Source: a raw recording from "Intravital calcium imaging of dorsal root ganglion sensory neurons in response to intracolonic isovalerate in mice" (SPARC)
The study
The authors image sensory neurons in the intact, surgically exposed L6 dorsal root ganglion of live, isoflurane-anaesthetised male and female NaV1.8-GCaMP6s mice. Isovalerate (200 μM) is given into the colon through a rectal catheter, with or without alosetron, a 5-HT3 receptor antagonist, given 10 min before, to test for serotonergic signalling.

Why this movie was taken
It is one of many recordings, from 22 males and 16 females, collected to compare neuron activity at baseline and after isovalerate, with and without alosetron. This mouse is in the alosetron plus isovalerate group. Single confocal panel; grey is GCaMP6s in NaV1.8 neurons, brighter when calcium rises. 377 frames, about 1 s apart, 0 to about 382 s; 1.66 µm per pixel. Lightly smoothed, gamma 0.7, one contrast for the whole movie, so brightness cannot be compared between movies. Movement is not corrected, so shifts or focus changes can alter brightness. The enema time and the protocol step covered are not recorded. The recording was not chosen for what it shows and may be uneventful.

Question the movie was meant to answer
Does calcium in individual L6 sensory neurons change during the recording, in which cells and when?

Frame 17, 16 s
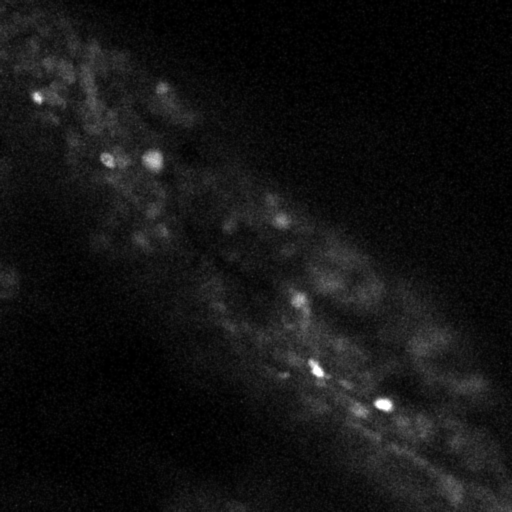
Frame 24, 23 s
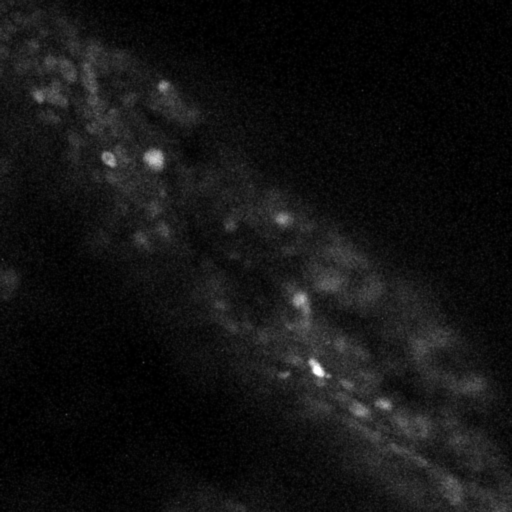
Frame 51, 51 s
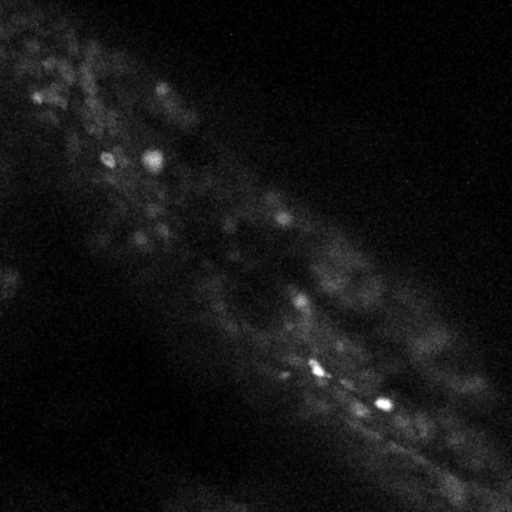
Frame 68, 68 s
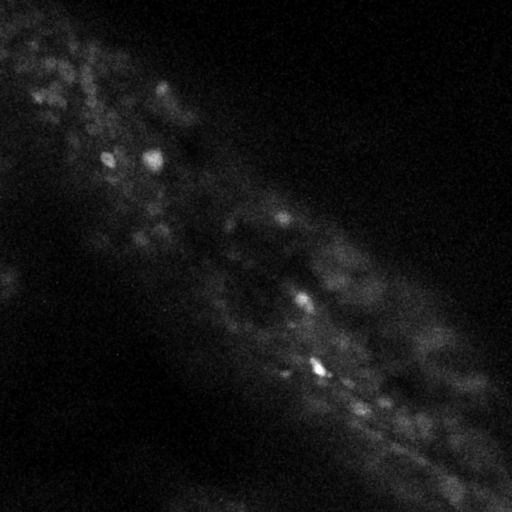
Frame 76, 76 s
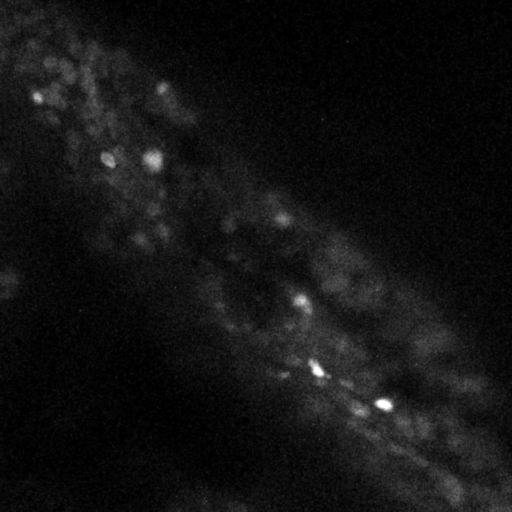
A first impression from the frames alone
A few widely separated sensory neurons repeatedly raise calcium within seconds of each other. Frames and notes: the lower neuron and the mid-ganglion margin soma, about 390 µm apart, rise together near 16, 43, 76, 130, 165 and 257 s. The small upper neuron joins near 16, 76, 165 and 213 s, and the soma beside the rim-bright cell near 16, 165, 213 and weakly 259 s. The somata between them stay steady. Established: sensory somata have few direct connections, and cross-excitation through satellite glia acts mainly on adjacent cells. Inference: a common peripheral event, such as a contraction of one target organ sensed by several afferents, fits best. Coincidences were noted by eye among cells that fire often, so chance is not excluded.

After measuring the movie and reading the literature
Two distant sensory neurons repeatedly fire together
In a living mouse's sensory ganglion, one nerve cell lit up eight times in about six minutes, each time within about two seconds of another cell 390 µm away (8 of 8), although that other cell also lit up alone about as often, which suggests but does not prove a shared input.

The decisive cause test, organ pressure or dorsal root section during imaging, cannot be run on these files. What can be tested is whether distant sensory somata, which are not expected to form a network, rise together more than chance.

One pair does. All 8 margin-soma onsets follow a lower-soma onset by one or two frames, at 389 µm. Shifted traces gave 1.5 matches on average and at most 6. Across all 28 multi-event pairs the family-wise p is 0.0175; jitter tests, corrected, run from 0.001 to 0.057. The link is one-sided, since 7 of the lower cell's 15 onsets have no detected margin onset. The other two named cells fail or barely pass, and not without the first event. The reader's four-cell claim therefore narrows to one pair.

Could processing have made this? The movie is a single confocal plane, not a projection as far as recorded, with smoothing, gamma and fixed contrast. Local smoothing cannot link cells 389 µm apart. With raw, unregistered pixels only 4 margin onsets are detected, and 4 of 4 match, so half the events depend on registration and background subtraction. Neuropil and frame shifts do not change at the events, and a large lower event at frame 208 left the margin cell flat. Of 35 regions between the cells, one, close to the lower cell, is event-locked at p<0.01. An indexing slip in checks and part of 35 was found and corrected in a check.

Of five other movies, one passes the same family-wise test: a female given isovalerate, with 14 of 17 onsets shared by a pair 68 µm apart (p=0.013) and 8 of 548 pairs beyond z=4 against about 1 expected. A very active male ganglion shows no excess, although planted followers there were found in 32 of 32 cells. Two others gave p=0.10, and the same mouse's second file has both cells silent.

A common drive is the best reading. That it is peripheral, or a contraction, is inference from anatomy; no regular rhythm was found. Central back-firing and somatic input remain possible. The nearest opened paper describes clustered firing of adjacent injured neurons, absent in uninjured ganglia. What remains new is one distant pair, and one closer group in another mouse. The dataset record does not mention timing between cells; the source paper was not found. I rate this a modest new case of a known kind.

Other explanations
1. Chance among active cells: family-wise p=0.0175 for this pair, 0.002-0.057 by jitter. About 0.1; likely for 'upper' and 'beside'.
2. Spinal drive back-firing several afferents: shown in cord slices (PMC9539274). Calcium cannot tell direction of spikes; not excluded. About 0.15.
3. Skin, tail, perineum or muscle input, such as twitches: no frame shift at onsets, but small distal twitches would not show. About 0.15.
4. Vascular 'clustered firing' (PMC12140901): there in adjacent injured cells, never in uninjured ganglia; this pair is 389 µm apart in a mouse not described as nerve-injured. About 0.05. The 68 µm pair in the other movie is less protected.
5. Glial spread: 34 of 35 ROIs between the cells are not event-locked. About 0.03; again less excluded at 68 µm.
6. Optical crosstalk or motion: lower-only events and flat neuropil. About 0.02.

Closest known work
Nearest opened: PMC12140901, in vivo calcium imaging of simultaneous DRG firing. Same: spontaneous co-activation of subsets. Differs: adjacent nerve-injured cells, vascular trigger, never in uninjured ganglia. Left as new: one far-apart pair, and one closer group in a second mouse, with no nerve injury described.
PMC9539274 (opened): back-firing of afferents time-locked to dorsal-horn bursts in slices. Same: shared timing. Differs: in vitro, central source.
PMC6513768 (passages): L6 colorectal afferents imaged ex vivo during distension. Same ganglion; evoked, no spontaneous synchrony in passages read.
PMC6288476 (passages): review; muscular afferents respond to contraction.
PMC6625980 (passages): in vivo DRG imaging, about 4% of cells active under anaesthesia; no pair synchrony in passages read.
PMC4983075 (abstract only): bladder afferents correlated with pressure in cats.

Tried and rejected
Four-cell ensemble in the main movie: not supported. Regular rhythm: p=0.17; p=0.034 only after dropping two events post hoc, rejected. Graded amplitude: Spearman p=0.051, not claimed (a check value misindexed). Dataset-wide synchrony: rejected, 1 of 5 other movies passes. Same pair in Image3: silent. Motion, neuropil, optical ghost: no support. My own seconds-for-frames slip in checks and part of 35: replaced by a check. Several single-pair p values at 0.0028 are the floor of the shift test, not exact.

